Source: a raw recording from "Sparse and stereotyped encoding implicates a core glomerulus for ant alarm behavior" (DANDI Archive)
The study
The authors image odour-evoked calcium signals in the antennal lobe, the brain's first smell centre, of living clonal raider ants (Ooceraea biroi). They ask how alarm pheromones are represented across glomeruli and how alike this is between individuals.

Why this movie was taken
It is one of many recordings, across ants, of alarm pheromones, general odorants or a paraffin oil control. Here a worker 97-104 days into adulthood received 3% 4-methyl-3-heptanone, an alarm pheromone, from 2.3 to 7.3 s. GCaMP6s (ObirOrco-QF2, 15xQUAS-GCaMP6s) in olfactory sensory neuron axons brightens as calcium rises. Two-photon imaging of the right antennal lobe; up is lateral, right is anterior, but the picture may be rotated or mirrored. 40 volumes, about 1.2 s apart, 0 to 47.18 s; 0.385 µm per pixel. Left: fluorescence, with dim planes brightened. Right: largest dF/F among the planes against the first two volumes, black 0% or less to white +154%; falls are not shown. Both panels project 8 of 33 planes (35-140 µm deep, 15 µm apart), so depth is lost and planes between are missing. Sideways movement was corrected per plane; depth drift and bleaching were not. Movement or drift can cause speckle, patches or bright edges on the right. The recording was not chosen for its content and may be uneventful.

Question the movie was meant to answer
Does fluorescence in the antennal lobe change around the odour pulse and, if so, where, when and for how long, as distinct from movement or drift?

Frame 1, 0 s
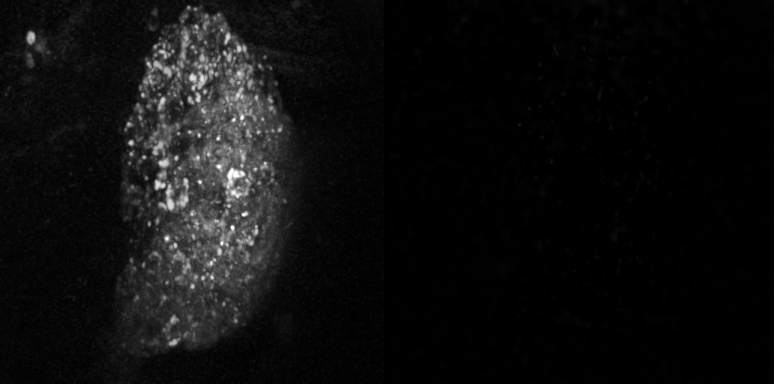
The olfactory sensory neurons of this worker ant end in the antennal lobe. Each has its cell body in the antenna, where odorant receptors paired with the co-receptor Orco open a cation channel when an odorant binds. Spikes then travel along the axon and calcium enters its terminals, driving transmitter release onto projection neurons and local interneurons. In insects generally, axons sharing a receptor converge on the same glomerulus, so an odour's identity becomes a spatial pattern; clonal raider ants have around 500 glomeruli. GCaMP6s here reports calcium in the Orco-positive axons, that is, the lobe's input rather than its output.

The pulse of 4-methyl-3-heptanone, due at 2.3 s, asks whether the alarm signal recruits a few glomeruli or many, and how long their input lasts.

For now the lobe is at rest, before odour. Axons fill an elongated, sharply bounded neuropil with resting GCaMP6s fluorescence, uneven and studded with bright puncta. Those puncta are probably reporter-rich varicosities or indicator aggregates, perhaps with some age-related autofluorescent granules, so brightness alone does not mean activity. The nearly blank dF/F map is expected, because this volume helps define the baseline; its faint specks are most likely noise or slight movement.

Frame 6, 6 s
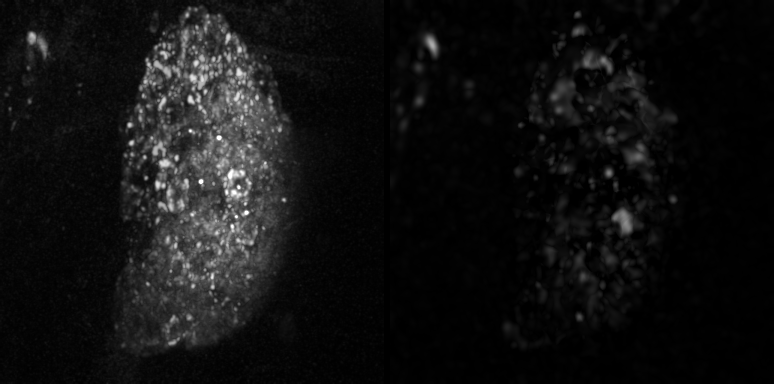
Sensory axons are probably starting to answer the alarm pheromone in two places, but the tissue is also moving, so calcium entry is only part of the explanation. At about 2.4 s, just after odour onset, weak dF/F patches appear near the tapered, nominally lateral end of the lobe. They stay faint through 5 s, then at 6 s many parts of the lobe rise together.

The first compact candidate comes at 5 s, a faint glomerulus-sized patch at the posterior edge, about 15% above rest while the brain is still close to its baseline position. At 6 s a second, roughly glomerulus-sized patch rises to about 44% in the middle of the lobe, where axons sharing a receptor could be firing together. Both come 2.5 to 4 s into the pulse, slow for direct receptor activation. The same ant shows the same delay in another recording with this odour, so a lag in odour delivery is likely.

Movement probably explains much of the rest. A structure outside the lobe gains a streak by 2.4 s, and by 6 s several resting puncta have dimmed or vanished, as if the brain shifted in depth; the posterior-edge patch loses its clear outline with that shift. The ant may be moving in response to the odour. True input should persist in the same place and then decay after 7.3 s.

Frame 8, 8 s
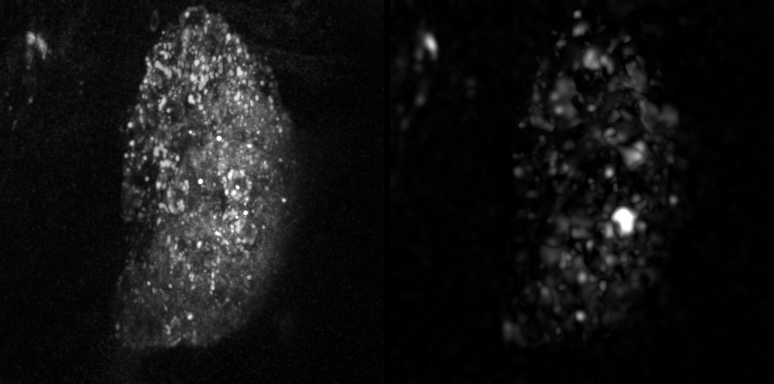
Axons converging on one small part of the lobe are now probably responding strongly to the alarm pheromone. The compact mid-lobe patch has risen in place over three successive volumes; it first touched the map's +154% ceiling at 7 s, and by 8 s most of it is there. The same spot has visibly brightened in the fluorescence, while the lobe outline and neighbouring puncta have barely moved since 7 s. This makes movement a weaker explanation for this patch than it was at 6 s. At roughly 10 µm across, it fits a single glomerulus, where many axons sharing one receptor would load calcium together.

The patch is still growing just after the nominal end of the pulse at 7.3 s. Late odour arrival, lingering pheromone and slow GCaMP6s kinetics could all contribute.

Patches toward the lateral end and in the medial half strengthened as the brain moved away from its baseline position, so displacement explains them better than input. The posterior-edge site seen faintly at 5 s cannot be read in this position. The bright structure outside the lobe holds steady, as expected after a lasting displacement.

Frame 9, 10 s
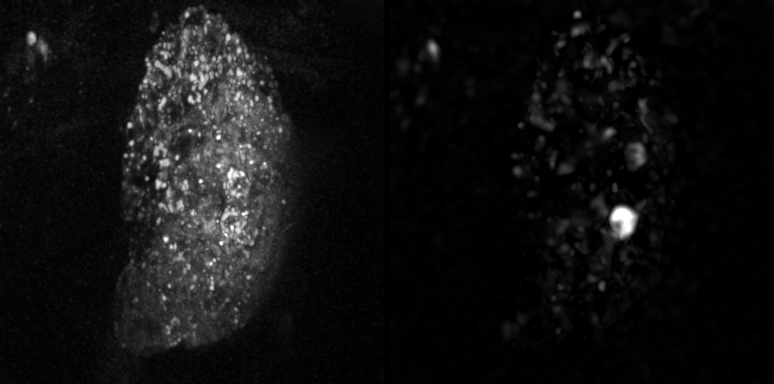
Sensory axons in the mid-lobe glomerulus are probably still loaded with calcium nearly 3 s after the pulse's nominal end, while most of the surrounding signal has collapsed. The brain seems to have shifted part of the way back toward its baseline depth: the structure outside the lobe is rounder again, and many resting puncta have changed. The scattered patches faded with that shift, so many were probably movement, although brief calcium signals could also have decayed. The mid-lobe patch kept its place and filled out into a rounded domain about 12 µm across, as expected for one glomerulus. Because its centre exceeds the map's ceiling, early decay there could be hidden; slow GCaMP6s, lingering pheromone or continued firing could each sustain it.

A dimmer, rounded patch about 9 µm across, lateral to the main one, survives the shift but weakens with it. It could be a second responding glomerulus, though resting axons still out of register would look the same. The patches near the lateral end have broken into specks, as expected for movement.

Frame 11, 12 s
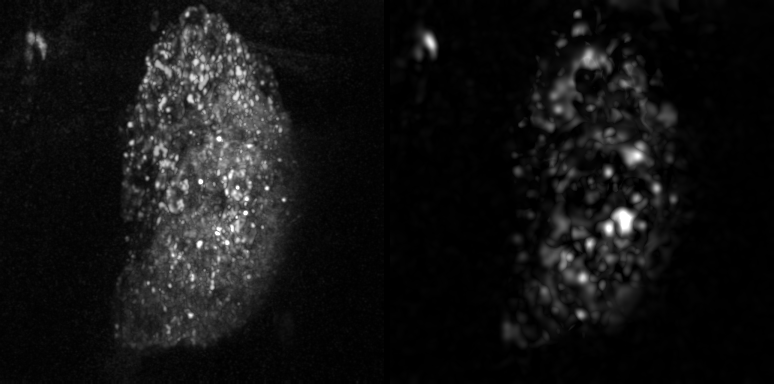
Sensory axons in two glomeruli probably still hold pheromone-evoked calcium at 11 s, one in the mid-lobe and one at the posterior edge, before the brain moves again by 12 s. The clearest view is at 11 s, when the brain was near its baseline position and most scattered signal was gone. The main domain still filled its rounded outline, but more of its interior had dropped below the map's ceiling, as expected if firing has ended and GCaMP6s is slowly decaying.

A compact patch about 9 µm across stands out at the posterior edge at 11 s, where one appeared faintly at 5 s, and the fluorescence brightens there too. This place was dark before the odour in nearly the same brain position, so resting axons sliding into view are a weak explanation. In another recording of this ant with the same odour, the same two places respond during the pulse. The patch therefore probably marks a second glomerulus, hidden from 6 to 10 s by displacement.

The patch lateral to the main one also persists, but that other recording leaves it nearly dark through the pulse, so movement is more likely there. At 12 s speckle returns across the lobe and puncta rearrange. This is probably displacement rather than widespread reactivation, so the loss of the posterior-edge patch, the smaller main patch and the brighter lateral one cannot be read as calcium changes.

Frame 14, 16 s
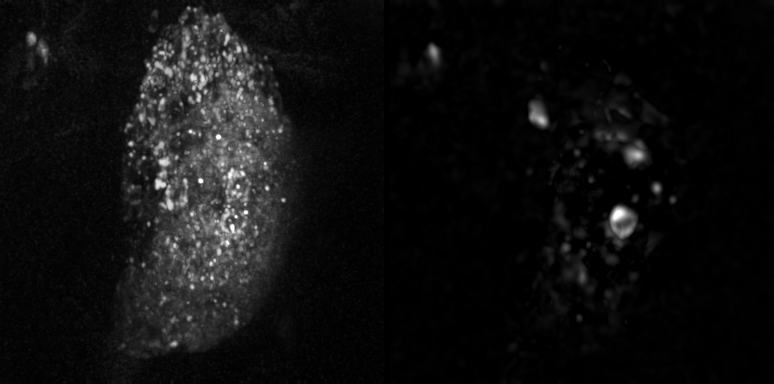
Sensory axons of the mid-lobe glomerulus probably still hold raised calcium almost 9 s after the pulse's nominal end. From 12 to 15 s the brain stayed displaced, with almost the same speckle in each volume. By 16 s it had largely returned toward its baseline position and most of that speckle vanished at once, so it was movement rather than widespread input. The main domain survives as a full rounded patch, most of it now below the map's ceiling with only a bright rim still touching it, which suggests slow decay. GCaMP6s usually decays faster than this, so lingering pheromone or continued firing is likely to contribute.

The posterior-edge patch has returned in the same place and with the same outline as at 11 s, about 60% above rest instead of about 80%. Coming back each time the brain nears its baseline position, and dimmer, fits a second glomerulus that displacement had hidden while its calcium also decayed.

The patch lateral to the main one is present in both brain positions but is stronger in the displaced one, so misaligned resting axons remain its likelier source. The structure outside the lobe has not fully realigned.

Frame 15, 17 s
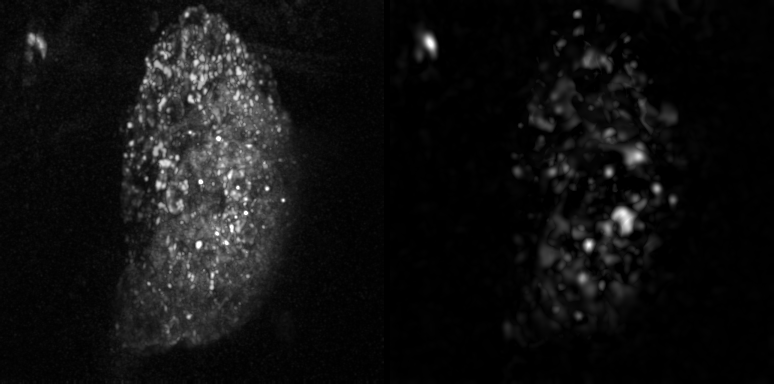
The brain has probably shifted again, so the calcium state of the sensory axons cannot be read cleanly at 17 s. Speckle returns across the lobe within one volume, the streak beside the structure outside it brightens as it did at 12 s, and a bright punctum appears in the medial half in both the fluorescence and dF/F. Bright resting axons or aggregates entering the sampled planes explain this better than hundreds of glomeruli firing together nearly 10 s after the pulse. Repeated jumps between positions suggest bouts of body or muscle movement, though their cause is not visible.

The mid-lobe glomerulus still shows raised signal in place, consistent with lingering calcium. The main domain's smaller, notched shape probably reflects a different slice through it, not sudden clearance. The lateral patch brightens with the shift, as misaligned axons would.

The posterior-edge patch loses its outline with the shift. Because it was absent near baseline position before the odour and present there afterwards, its loss now is best read as the glomerulus moving out of the sampled planes, not as its calcium clearing in one second.

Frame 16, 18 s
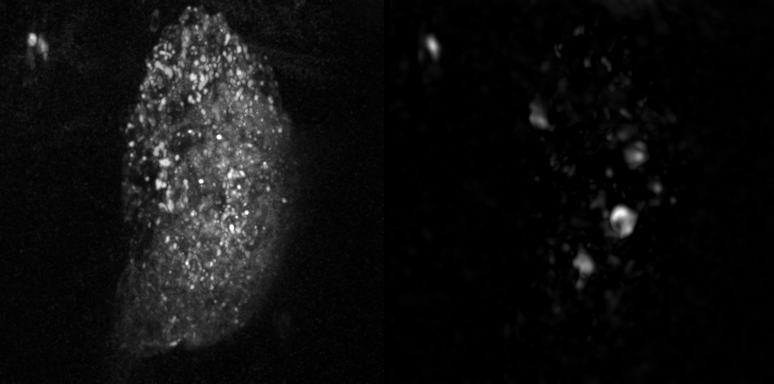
Sensory axons of the mid-lobe glomerulus probably still hold raised calcium almost 11 s after the pulse's nominal end. The brain has moved back toward its baseline position, and nearly all the 17 s speckle disappears in one volume, leaving a few compact, glomerulus-sized patches. The main domain recovers its rounded outline, confirming that its notched shape at 17 s was not clearance. Its rim is now brighter than part of its interior, perhaps because calcium is uneven among its axon terminals, though a bright resting punctum beside the dark spot could lower dF/F there.

The posterior-edge patch returns where it was at 11 and 16 s, now about 34% above rest. Its return at this brain position, weaker than before, further supports a second glomerulus clearing calcium, though imperfect realignment could exaggerate the fall. The patch lateral to the main one is again rounded and only moderately raised.

A patch about 8 µm across, medial to the main one, now stands out. Late or lingering input is possible, but it was not seen at 11 or 16 s near this position and the structure outside the lobe remains offset, so this patch needs to persist.

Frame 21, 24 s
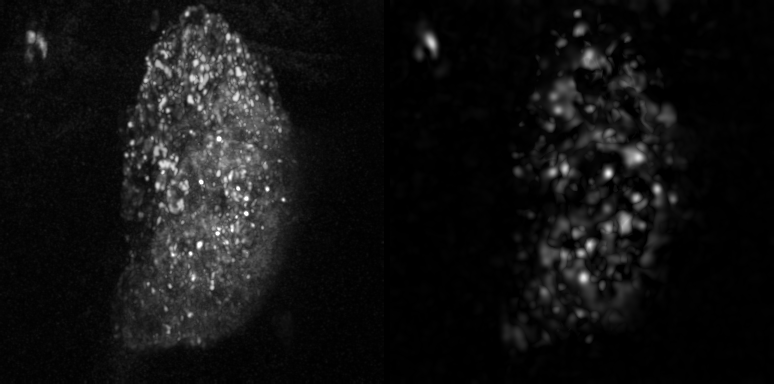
Sensory axons of the mid-lobe glomerulus are probably still clearing calcium slowly more than 14 s after the pulse's nominal end. The cleanest view is at 22 s, when the brain came close to its baseline position and most speckle vanished. The main domain kept its rounded outline but had fallen from about 76% at 18 s to about 52%, with the same bright rim and dark interior spot. Across the volumes nearest baseline position since 10 s, its signal falls with a time constant of roughly 14 s.

The posterior-edge patch is again clear at 22 and 23 s, near baseline position, and is lost by 24 s with the next shift. It probably also still holds some calcium, though its level varies with alignment.

The patch lateral to the main one was much fainter at 22 s, then brightened at 23 s as displacement resumed, so displacement supplies most of its signal. The medial patch split into puncta as the brain moved and re-formed at 22 s, so it remains doubtful. By 24 s speckle fills the lobe and the main domain looks fragmented. This is probably another, larger shift, not renewed input or sudden clearance.

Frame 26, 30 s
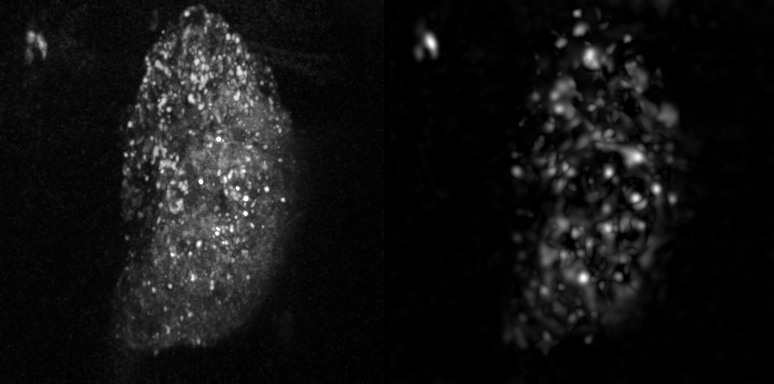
The antennal lobe has settled in its displaced position rather than jumping back, so sensory-axon calcium still cannot be measured cleanly. From 24 to 30 s most speckles keep their places and the structure outside the lobe stays split, which supports the large shift suggested at 24 s. Hundreds of glomeruli firing steadily this long after the pulse would be a much less likely explanation.

Within this fairly stable view, a compact mid-lobe block, perhaps a remnant of the main responding glomerulus, fades gradually and by 30 s is no brighter than its surroundings. That direction fits continued calcium clearance, but some neighbouring spots also dim while others brighten, so slow depth drift could do the same. The posterior-edge glomerulus shows nothing above its surroundings, probably because it lies outside the sampled planes here.

The bright patch lateral to the main one does not fade at all, and a streak extends from it. Such steady signal more than 20 s after the pulse fits misaligned resting axons, not a glomerulus clearing calcium. No new odour-linked input is evident.

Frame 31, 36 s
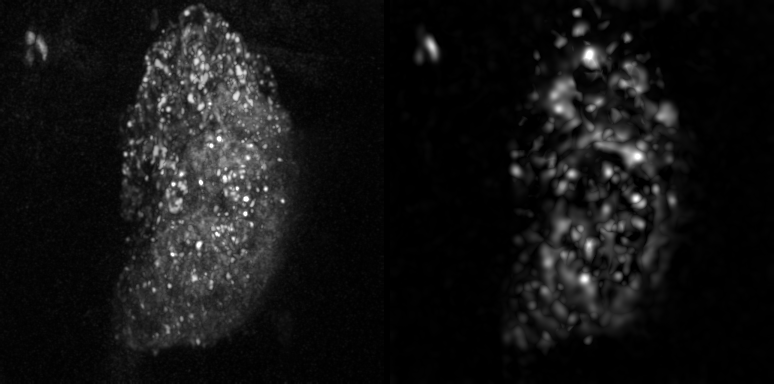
The antennal lobe stays in its displaced position from 30 to 36 s, with no clear sign of new input from the sensory axons. Nearly every speckle keeps its place and the structure outside the lobe remains split, so most of this map still reports misaligned resting axons rather than firing.

Several broader patches in the lateral half, along with the streak, strengthen slightly and gradually, while faint streaks along the anterior edge of the medial half come and go between volumes. Axons recruited by the pheromone would be unlikely to brighten together nearly 30 s after the pulse. Slow depth drift on top of small movements explains this better, though weak spontaneous activity cannot be excluded.

The mid-lobe responding glomerulus does not reappear as a rounded domain. Its axons may have cleared their calcium, or the glomerulus may simply lie outside the sampled planes; only a return toward baseline position could separate these.

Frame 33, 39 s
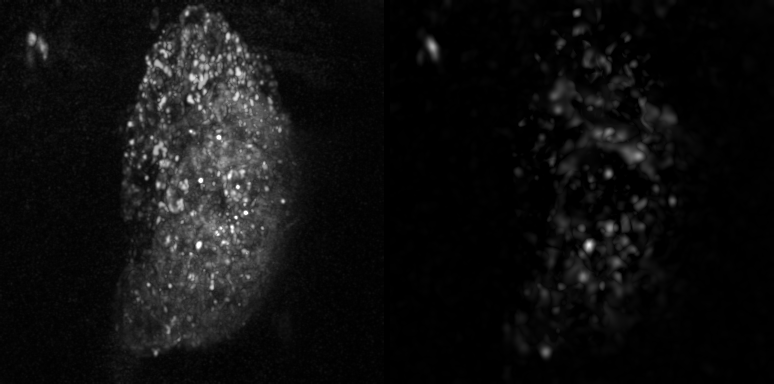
The antennal lobe is probably moving back toward its baseline position after about 15 s displaced, so most of the signal lost here reflects realigned axons rather than cleared calcium. Broad patches weaken in both halves by 38 s, somewhat more in the medial half, and by 39 s patches across the lobe have collapsed together while resting puncta rearrange. Calcium clearance would be unlikely to switch so abruptly in so many glomeruli. The structure outside the lobe is still streaked, so the return is incomplete.

The mid-lobe responding glomerulus does not reappear as a rounded domain; only small spots remain in the middle of the lobe. This favours its axons having cleared most of their calcium by now, more than 30 s after the pulse, though it may still lie outside the sampled planes. The posterior-edge glomerulus does not reappear either.

The streak lateral to the mid-lobe site dims but survives, and the brightest medial spot coincides with a bright resting punctum. A small spot also appears at the medial edge of the lobe, on a punctum that brightens in the fluorescence. All three probably reflect residual misalignment rather than odour input.

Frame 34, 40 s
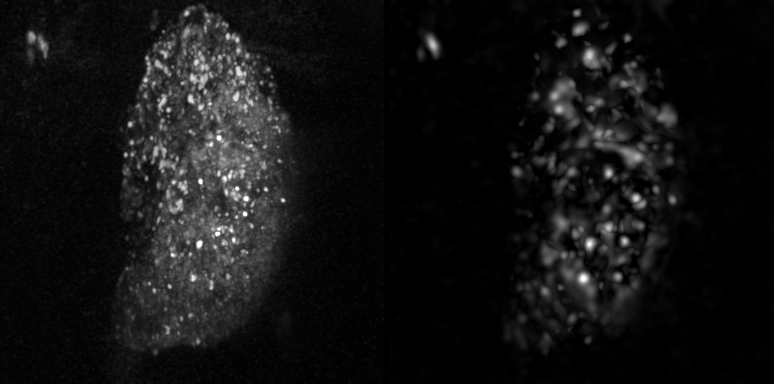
The brain has probably slipped back toward its displaced position, so the sensory axons again cannot be read as newly active at 40 s. Within one volume, speckle and broader patches strengthen across both halves of the lobe. Several of the sharpest dF/F spots in the medial half coincide with bright puncta in the fluorescence, some of which have just appeared or brightened. Resting axons or aggregates entering the sampled planes explain this better than many glomeruli firing together more than 30 s after the pulse, though weak spontaneous firing could be hidden among them. The return I described at 39 s was therefore brief rather than a lasting recovery.

The lateral streak brightens along with everything else, which again suggests misalignment rather than input. The mid-lobe responding glomerulus still shows only separate spots where its rounded domain was. That is compatible with cleared calcium, but this view cannot confirm it.

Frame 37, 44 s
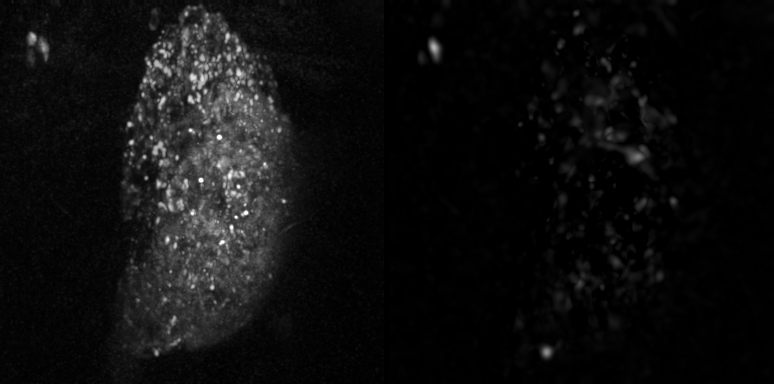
By 44 s, sensory axons of both responding glomeruli have probably cleared most of the calcium raised by the pheromone. The brain stayed displaced through 42 s, with nearly the same speckle in each volume, then returned close to its baseline position. Signal across both halves collapsed within one volume, confirming that most of it was misaligned resting axons.

This is a much clearer view than at 39 s, and only faint specks remain where the mid-lobe domain stood at 22 s. At 19 to 21 s the brain was about as far from its baseline position and that domain was still obvious, so displacement alone does not easily explain its absence. Its fluorescence is back at the resting level once the lobe's overall dimming of about 7% is allowed for. The posterior-edge patch is gone too. The structure outside the lobe is still offset, so complete clearance is not proven.

The thick end of the lateral streak outlasts its surroundings, although dimmer. Residual misalignment remains likely, but weak lingering calcium there is possible. The compact spot at the medial edge, first seen at 39 s, is clear again and coincides with a bright punctum, so it probably reflects a small edge shift rather than input.

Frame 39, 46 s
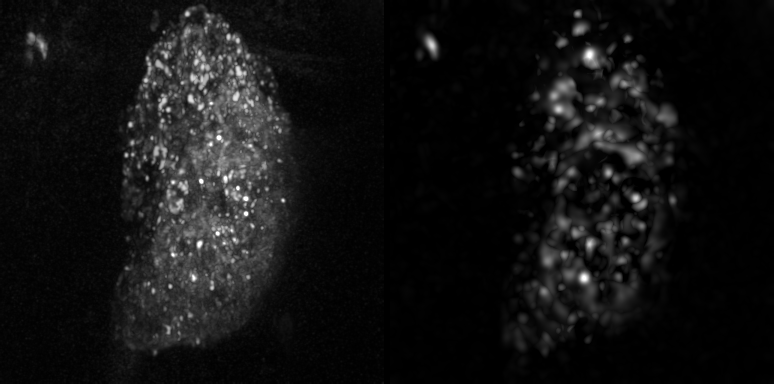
The brain has probably slipped in depth again, so the sensory axons cannot be read as newly active at 46 s. Signal rises slightly at 45 s in parts of both halves, then strengthens across the whole lobe by 46 s as resting puncta rearrange. Two of the sharpest new dF/F spots coincide with bright puncta in the fluorescence. Resting axons entering the sampled planes explain this better than many glomeruli firing nearly 40 s after the pulse, though isolated spontaneous input could be hidden.

The spot at the medial edge persisted at 45 s but mostly faded with the shift, so it follows brain position and its persistence does not establish input. The lateral streak again brightens, favouring misalignment over lingering calcium.

No rounded domain re-forms at the mid-lobe or posterior-edge glomerulus. The strongest evidence for odour input therefore remains the mid-lobe signal, rising around 6 to 8 s, still present at 22 s and largely gone by 44 s. The posterior-edge signal, faint at 5 s and clear at 11, 16, 18, 22 and 23 s, comes second. Weak or brief responses elsewhere cannot be excluded.

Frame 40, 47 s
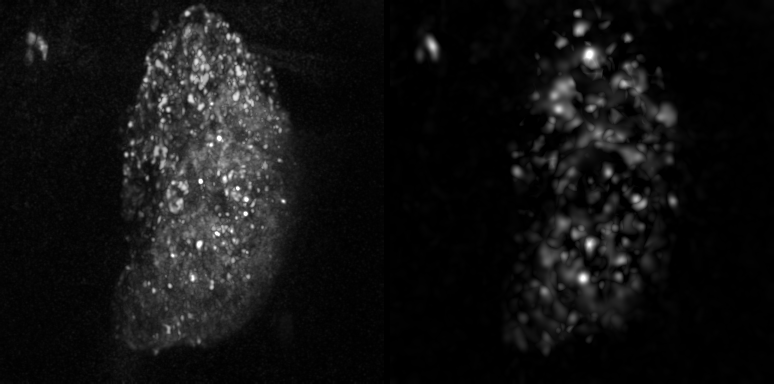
The antennal lobe stays displaced from 46 to 47 s, and its sensory axons show no clear new input as the recording ends. Nearly every dF/F spot keeps its place. The lateral streak and a faint band along the anterior edge dim slightly, while small spots near the posterior and anterior margins brighten. Such mixed, small changes fit a slight further depth shift better than coordinated firing or calcium clearance.

The mid-lobe glomerulus still shows only separate spots where its rounded domain stood. The movie therefore ends with one strong response, in the mid-lobe, and a second probable one at the posterior edge, each probably formed by axons sharing a receptor that detects the alarm pheromone. The mid-lobe decay is far slower than GCaMP6s alone would explain, so lingering odour or continued firing probably prolonged it, but displacement after 24 s hides when it ended. Sparse recruitment is the simplest reading of this trial, although unsampled planes and movement could conceal other responding glomeruli.

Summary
Olfactory sensory neurons carry odour signals from the ant's antenna into the antennal lobe. There, axons thought to share a receptor converge on one glomerulus, and GCaMP6s reports calcium entering them. At 0 s the axons were at rest, with bright puncta that mark uneven reporter rather than activity. Weak patches and the first brain displacement appeared by 2.4 s, around odour onset.

Two glomeruli then probably responded. A patch at the posterior edge appeared faintly at 5 s, was hidden by displacement, and stood out at 11 s at about 80% above rest. A mid-lobe signal emerged at 6 s, first touched the map's +154% ceiling at 7 s and filled a rounded domain about 12 µm across at 10 s. It fell below the ceiling after 16 s, averaged about 50% at 22 s, and left only faint specks at 44 s.

Meanwhile the brain shifted repeatedly between positions, staying displaced from 12 to 15 s and for most of the time after 24 s. Each shift moved resting axons through the sampled planes, so speckle across the lobe rose and collapsed together without widespread firing.

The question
The movie answers mostly yes. Fluorescence rises after the odour in a compact mid-lobe domain, probably a single glomerulus. It grows in place from 6 to 8 s, stays rounded at 10, 11, 16, 18 and 22 s, and is largely gone by 44 s; displacement hides when it ended. A second domain at the posterior edge shows at 5, 11, 16, 18, 22 and 23 s, whenever the brain is near its baseline position. It was absent there before the odour and at 44 s. In another recording of this ant with the same odour, steadier during the pulse, the same two places respond from about 5 to 6 s. With 6-methyl-5-hepten-2-one neither does, although the brain also moved.

The patch lateral to the main one is probably movement: it strengthens with displacement, outlasts the response, and was almost dark during the pulse in that other recording. The medial patch (18 and 22 s) is doubtful. Widespread signal at 6 to 8, 12 to 15, 17, 24 to 38, 40 to 42 and 46 to 47 s is mostly movement. Without a paraffin oil control or the missing planes, other responding glomeruli cannot be excluded.

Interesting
1. The response started 2.5 to 4 s after nominal odour onset and decayed slowly, with a time constant near 14 s in the mid-lobe. GCaMP6s transients in mouse sensory neurons decay with a time constant of about 0.7 s (PMC5898788). The same ant's other trial with this odour shows a similar delay and slow decay, so both are probably features of delivery or of these neurons. Odour lingering at the antenna, continued receptor firing or altered presynaptic inhibition could explain the decay. I am fairly sure of the persistence and unsure of the cause. Measuring odour delivery with a photoionisation detector while recording antennal spikes would test it.

2. The brain jumped between similar positions, first near odour onset. Workers do become unsettled and are repelled by 4-methyl-3-heptanone (PMC9941220), so an alarm-related motor response is possible, but later jumps had no obvious trigger. I am confident of the displacement and unsure of any link to odour. Filming the body during repeated pheromone and paraffin oil trials would test it.

3. The main domain showed a bright rim and dark interior spot at 18 and 22 s. A bright resting punctum lies within about 2 µm of that spot, so it probably lowers dF/F there, though calcium may also differ among terminals within one glomerulus. My confidence is low. Denser volumes with a calcium-insensitive red reference and depth correction would separate these.

